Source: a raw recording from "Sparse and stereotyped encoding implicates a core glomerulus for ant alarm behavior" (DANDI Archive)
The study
The authors image odour-evoked calcium responses in the antennal lobe, the brain's first smell centre, of living clonal raider ants (Ooceraea biroi). They ask how alarm pheromones are represented across its glomeruli, and how alike this is between individuals.

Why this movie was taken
It is one of many recordings in which ants received an alarm pheromone, a general odorant or paraffin oil (negative control); it was not chosen for what it shows and may be uneventful. This worker, 98-104 days into adulthood, received the alarm pheromone 4-methyl-3-hexanol (12%) from 2.3 to 7.3 s. GCaMP6s is expressed in olfactory sensory neurons (ObirOrco-QF2, 15xQUAS-GCaMP6s), whose axons end in the glomeruli; it brightens as calcium rises. Right antennal lobe; up is lateral, right is anterior, but the picture may be rotated or mirrored. Left: fluorescence, dim planes brightened. Right: largest dF/F among planes against the first two volumes, black (0% or less) to white (+172%); falls are not shown, and movement or depth drift can cause speckle, patches or bright edges. Maximum projection of 8 of 33 planes, 35-140 µm deep, so depth is lost and some planes are missing. Sideways movement was cancelled; bleaching was not corrected. 40 frames, about 1.2 s apart, 0-47.18 s; 0.385 µm per pixel.

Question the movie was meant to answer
Does calcium change in the antennal lobe around the odour pulse, and if so where, when and for how long?

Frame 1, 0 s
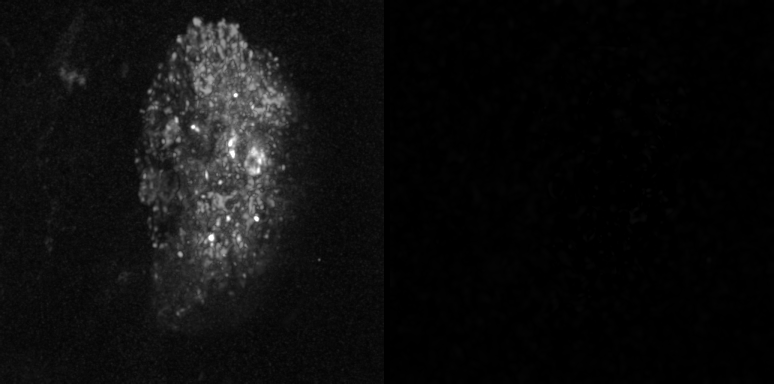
The antennal lobe is waiting for odour, its sensory axon terminals at rest. Olfactory sensory neurons in the antenna carry receptors built from a tuning odorant receptor plus the co-receptor Orco, and neurons sharing a receptor generally send their axons to the same glomerulus. There they synapse onto projection neurons and local interneurons, which carry no sensor here. When an odorant opens the receptor channels, the neurons fire and calcium enters their terminals, so GCaMP6s reports the input to each glomerulus. Clonal raider ants have roughly 500 glomeruli per lobe, and the experiment asks whether 4-methyl-3-hexanol, arriving at 2.3 s, recruits many of them or a select few.

Resting GCaMP6s outlines one elongated lobe packed with fine puncta, probably axon terminals and varicosities, with a few ring-like clusters that may be single glomeruli. The brightest spots need not be active, since sensor level, axon density and resting calcium all affect brightness, and one end is dim, perhaps because it holds fewer labelled terminals or lies deeper. The dF/F map is almost empty, as it must be, because this volume helps define the baseline; it cannot rule out steady spontaneous firing.

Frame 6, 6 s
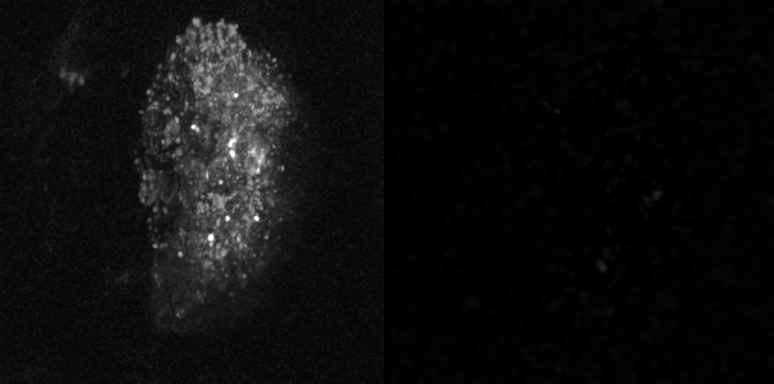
Most of the lobe's sensory input is still quiet well into the pulse, but a few terminals may be starting to load calcium. The dF/F map stays near baseline through 4 s. At 5 s a small paired patch appears near the border with the dim end of the lobe, and it is still there, fainter, at 6 s. A second patch joins it at 6 s near one side of the lobe. Both are weak, far below the top of the scale.

If these are odour responses, a few receptor types are probably driving one or two glomeruli; the lag after 2.3 s could include odour travel to the antenna as well as receptor activation and calcium build-up. The first patch is the more convincing because it persists. The second has been seen only once, and the bright ring-like cluster nearby looks dimmer and altered, so slight depth drift could contribute. Nothing suggests broad recruitment.

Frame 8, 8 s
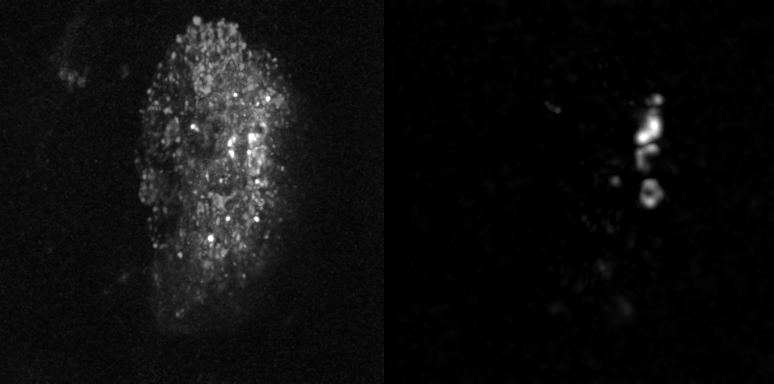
A small group of glomeruli has now been recruited: their sensory terminals load calcium abruptly around the end of the pulse while most of the lobe stays near baseline. By 7 s a ring and two irregular patches light up in a row along one flank of the lobe, with a small spot beside them. By 8 s the centre of the largest patch already reaches the top of the scale, and another spot stands out at the far end of the row. The raw fluorescence brightens along the same flank, which drift alone would not easily explain.

The ring grew from the second patch seen at 6 s. The first patch is still faint but roughly doubles by 8 s, and a diffuse patch starts to rise in the dim end itself, so weaker inputs may be joining at the same moment. The ring's dark core suggests terminals concentrated at the glomerular rim, as in most honeybee glomeruli (PMC3807565). Calcium still rising at 8 s, after the nominal offset, probably reflects delayed odour arrival or lingering odour, plus slow calcium and GCaMP6s kinetics. The row may hold several receptor types, but the projection cannot give a glomerulus count.

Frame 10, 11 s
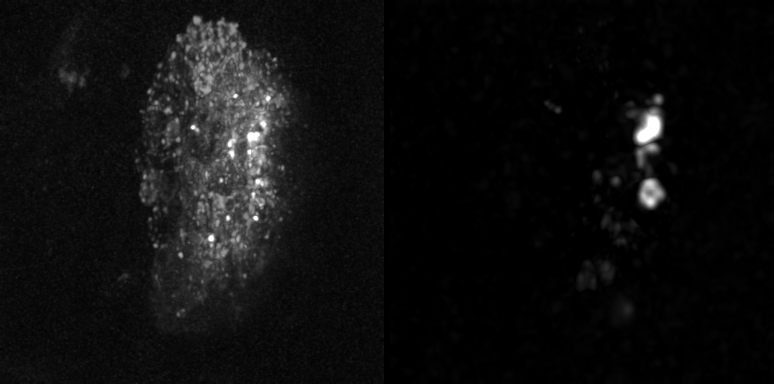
The same few glomeruli stay recruited more than 3 s after the nominal end of the pulse, and a set of much weaker inputs has joined them toward the dim end. In the row, terminals in the largest patch keep dF/F above the top of the scale, hiding the true peak, and the ring brightens too, its core partly filling in. The angular patch between them has levelled off or dimmed slightly, as has the small spot at the far end of the row.

This divergence suggests that the row contains more than one receptor type. A sensitive receptor could keep firing its neurons on lingering odour while others adapt; in flies, local interneurons also inhibit sensory terminals (PMC4994068), but that is untested here. Slow GCaMP6s decay can prolong a signal, but a continuing rise suggests continued calcium entry.

Between the row and the dim end, several small patches, a faint pair and one diffuse patch rise by only about 10-25% from 8 to 11 s. In another trial of this odour in the same ant, weak patches appear in the same region at the same time, and a different pheromone does not evoke that pattern, so these are probably weak odour responses rather than drift. Most of the lobe remains near baseline.

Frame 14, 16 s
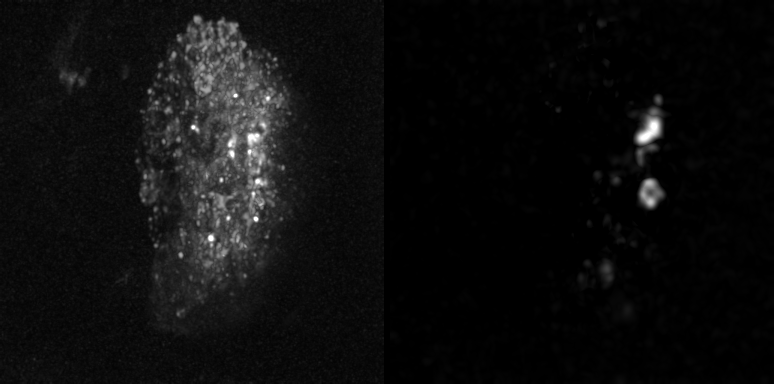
The recruited glomeruli have passed their peak and are shedding calcium slowly, more than 8 s after the nominal odour offset. Terminals in the largest patch fall gradually out of saturation from 12 s, and by 16 s two bright lobes emerge within it, perhaps neighbouring glomeruli or two terminal clusters in one. The ring has lost about a quarter of its signal and its dark core shows more clearly, while the angular patch fades faster, by nearly half.

This contrasts with the abrupt onset around 7 s. GCaMP6s unbinds calcium slowly, but so shallow a fall over several seconds suggests that some firing continues, probably on lingering odour, or that terminals clear a large calcium load slowly. Uncorrected bleaching could add to the decline.

Of the faint pair toward the dim end, one patch wanes while its partner still strengthens slightly, so they may not be one unit; a slow, weak response is likely, though drift could shape it. The small patches scattered between the row and the dim end are fading. No new glomerulus is clearly recruited, so the response stays sparse.

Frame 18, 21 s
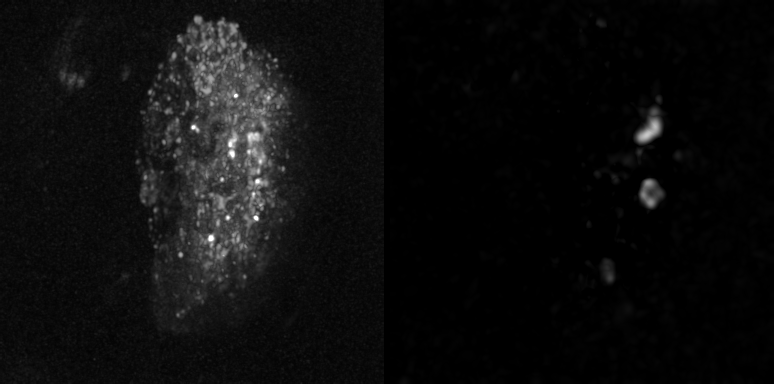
The recruited glomeruli keep clearing calcium, but at different rates, and almost 14 s after the nominal odour offset two of the inputs are still clearly raised. Terminals in the largest patch fall steadily below the top of the scale, its two lobes dimming almost in step, so they could belong to one terminal population. The ring loses nearly a third of its signal since 16 s, little slower than the largest patch, and keeps its dark core, while the angular patch between them sinks almost to baseline.

All these terminals carry the same sensor, so the angular patch's return argues that slow GCaMP6s unbinding alone does not sustain the others, although their larger calcium load could also take longer to clear. Lingering odour acting on more sensitive receptors, or firing that outlasts the odour, would both fit.

Toward the dim end, one faint patch persists while its neighbour nearly vanishes. A very weak spot beside the row from 17 s is too faint to call recruitment.

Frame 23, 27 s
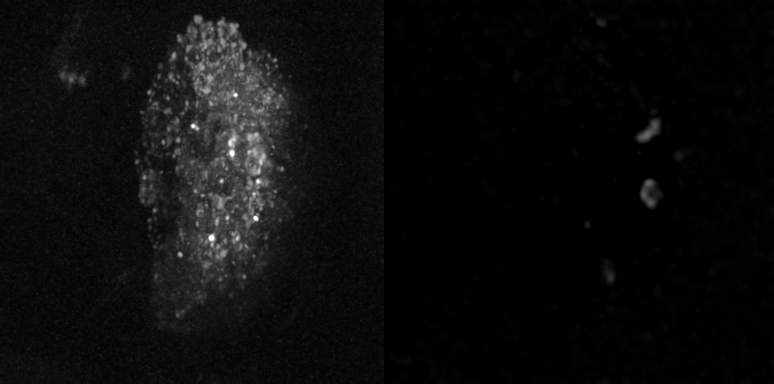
The recruited glomeruli are still returning toward rest, and nearly 20 s after the nominal odour offset their sensory terminals hold only part of their earlier calcium rise. Terminals in the largest patch lose signal smoothly, while the ring dims more slowly and now matches or slightly exceeds it, having been clearly weaker at 21 s. Calcium load alone therefore cannot easily set the duration, because the input with the smaller rise is outlasting the larger one. The ring's receptor type may be more sensitive to residual odour, or its neurons may adapt less or clear calcium more slowly. Bleaching could contribute to the shared decline but does not readily explain this difference.

The two lobes of the largest patch still fade nearly together, which gives no support for separate terminal populations. The angular patch is back at baseline. The weak spot beside the row persists in nearly every volume, so it is probably more than noise, though slow drift remains possible. No new input is clearly recruited.

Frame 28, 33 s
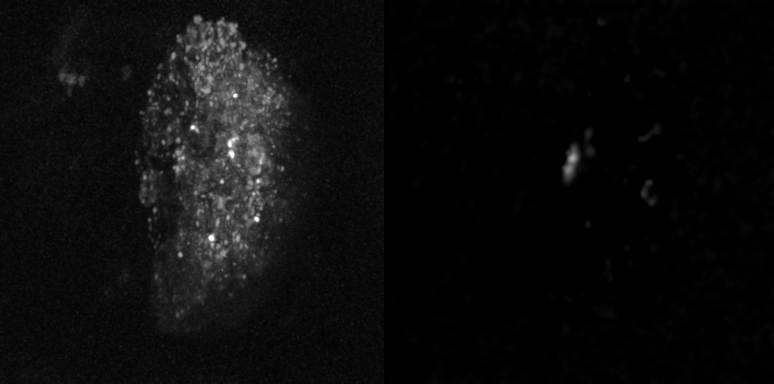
A separate group of sensory terminals abruptly gains calcium about 22 s after the nominal odour offset, just as the original response nears its end. An elongated patch across the lobe from the recruited row shows faintly at 29 s, jumps by 30 s and holds through 33 s, with two weaker spots beside it. Puncta there also seem to brighten in the raw fluorescence.

This input stayed near baseline throughout the odour response, so a direct response to the pulse is unlikely. Spontaneous firing, a stray odour or antennal movement could each drive it; a small depth shift is possible, though the rest of the lobe shows no matching disturbance.

Meanwhile, the largest patch shrinks to a thin remnant and the ring opens into a weak crescent, so the ring's longer-lasting input is now ending too. The weak spot beside the row and the faint patch toward the dim end have almost vanished.

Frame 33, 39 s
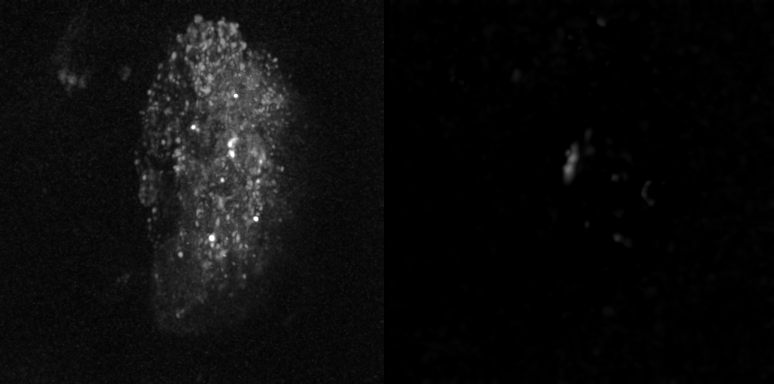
The odour-driven input has all but ended, and the late-activated terminals across the lobe have dimmed by nearly a third without returning to rest. The last remnant of the largest patch sinks to baseline by about 36 s, while the ring persists as a faint, thinning crescent, so its input remains the longest-lasting of the recruited row, more than 30 s after the nominal odour offset.

The late patch slips gradually from 34 s, with a sharper step down by 39 s, and the weaker spots beside it dim as well. Falling calcium after a sudden rise, or firing that merely fluctuates, would both fit so partial a decline; a slow drift in depth could look similar. It is too small a fall to show how quickly these terminals clear calcium, so it says little about the slow tails of the odour response.

A few weak spots flicker between the two groups, and another appears toward the dim end only at 39 s; these are too faint or brief to call recruitment.

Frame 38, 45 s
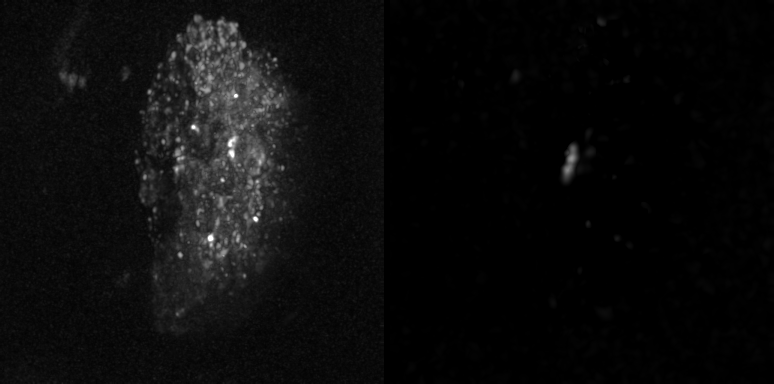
The odour-driven response has ended, while the late-activated terminals across the lobe regain all the calcium signal they had lost. The ring's crescent breaks up around 41 s and is practically at baseline by 42 s, closing its input about 34 s after the nominal odour offset.

The late patch brightens from 41 s, matches its earlier maximum at 42 s and dips only slightly by 45 s, filling out along its length, and a weak neighbour persists beside it. Renewed or fluctuating firing in these sensory neurons, unrelated to the pulse, would explain this better than one calcium load being slowly cleared. A raised level lasting some 15 s also makes a small local depth shift harder to exclude, although the lobe's other puncta look stable and individual puncta within the patch stay bright.

Weak spots elsewhere come and go without clear recruitment, so most inputs remain near baseline.

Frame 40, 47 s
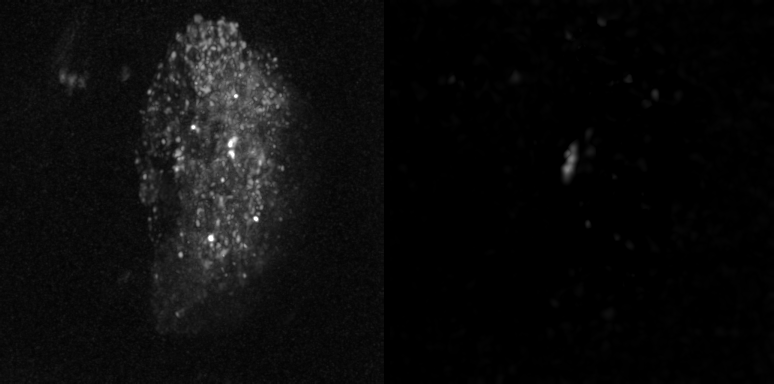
The lobe ends the recording with its odour-recruited terminals at rest and one group of inputs, across the lobe from them, still holding raised calcium. That late patch keeps its elongated form through 47 s, somewhat dimmer than at 45 s, about 17 s after its jump. Continued firing in these sensory neurons would best maintain such a level, probably independent of the pulse: in two other odour trials on this ant the same site stays quiet at this time, while sustained patches arise late at other places. A small lasting depth shift there is still not excluded.

Several weak spots appear near the end of the lobe opposite the dim one, most clearly at 47 s. They are too faint and brief to call recruitment, and a slight depth shift could produce them together.

Overall, 4-methyl-3-hexanol was followed by sparse input: a few neighbouring patches rose around 7 s, peaked between 8 and 11 s and decayed at different rates, the ring last at about 42 s, with a set of weak inputs toward the dim end. The same row rose at the same time in another trial of this odour in this ant. Missing planes still prevent a full glomerular map.

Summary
Olfactory sensory neurons carry odour information from the antenna to glomeruli, where GCaMP6s reports calcium in their terminals. Before the pulse, and for the first seconds of it, these terminals stayed near baseline. Weak patches appeared at 5-6 s, then a few neighbouring inputs along one flank rose abruptly around 7 s, close to the nominal odour offset. The angular patch peaked at 8-10 s; the largest patch saturated the scale from 8 s, most widely near 11 s, when a ring with a dark core also peaked. A set of much weaker inputs rose toward the dim end from 8 s, while most of the lobe stayed quiet.

The inputs then recovered separately. The angular patch neared baseline by 21 s, the largest patch reached it by about 36 s, and the ring by about 42 s. Differences in receptor sensitivity, adaptation or calcium clearance probably set these durations. From 29-30 s, a different group of terminals across the lobe gained calcium, dimmed by nearly a third by 39 s, fully recovered at 42 s and remained raised at 47 s, probably independently of the pulse.

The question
Yes: calcium rises in a few neighbouring inputs along one flank of the lobe, and weakly (about 10-25%) in several patches toward the dim end. Clear recruitment begins around 7 s, peaks at 8-11 s and lasts until roughly 20 s in the angular patch, 36 s in the largest and 42 s in the ring. The frames at 0, 11, 21 and 39 s show baseline, peak, uneven decay and near-recovery.

The movie answers partly. Timing and sparseness are clear in the planes shown, and sparse alarm-pheromone input is also the rule in related recordings from this species (PMC11265976). The late patch shows that calcium can also rise without a pulse, so this trial alone could not prove odour causation; but the same row rose at the same time in another trial of this odour in this ant, and 6-methyl-5-hepten-2-one evoked a different pattern, so the row's response is very probably to the odour. Missing planes, lost depth, hidden falls and saturation prevent a glomerulus count, a full map and a true peak.

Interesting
1. The ring outlasts the initially stronger largest patch. Its receptor type may be more sensitive to residual odour, or its neurons may adapt less or clear calcium more slowly. I am fairly sure of the difference in this trial, less sure that it is constant, since the two faded more nearly in parallel in the repeat, and unsure of the cause. Varying dose and pulse length while measuring odour at the antenna, with recordings from single sensilla, could separate these.

2. The late patch stays raised for about 17 s, beginning some 22 s after nominal offset. It could reflect spontaneous firing, a stray odour or antennal movement. I am moderately confident that it is calcium, because discrete puncta brighten and other trials show sustained late patches at other sites; local depth shift remains possible. Odour-free recordings with a calcium-insensitive reference label and antennal video would test this.

3. A ring-like cluster bright at rest dims steadily from the first seconds, before any clear odour response, and ends about 40% lower while the lobe as a whole falls about 18%. The early start argues against odour-evoked inhibition as the main cause; depth drift, bleaching or the end of earlier spontaneous activity fit better, but confidence is low. Signed dF/F in individual planes, repeated with paraffin oil, would distinguish them.

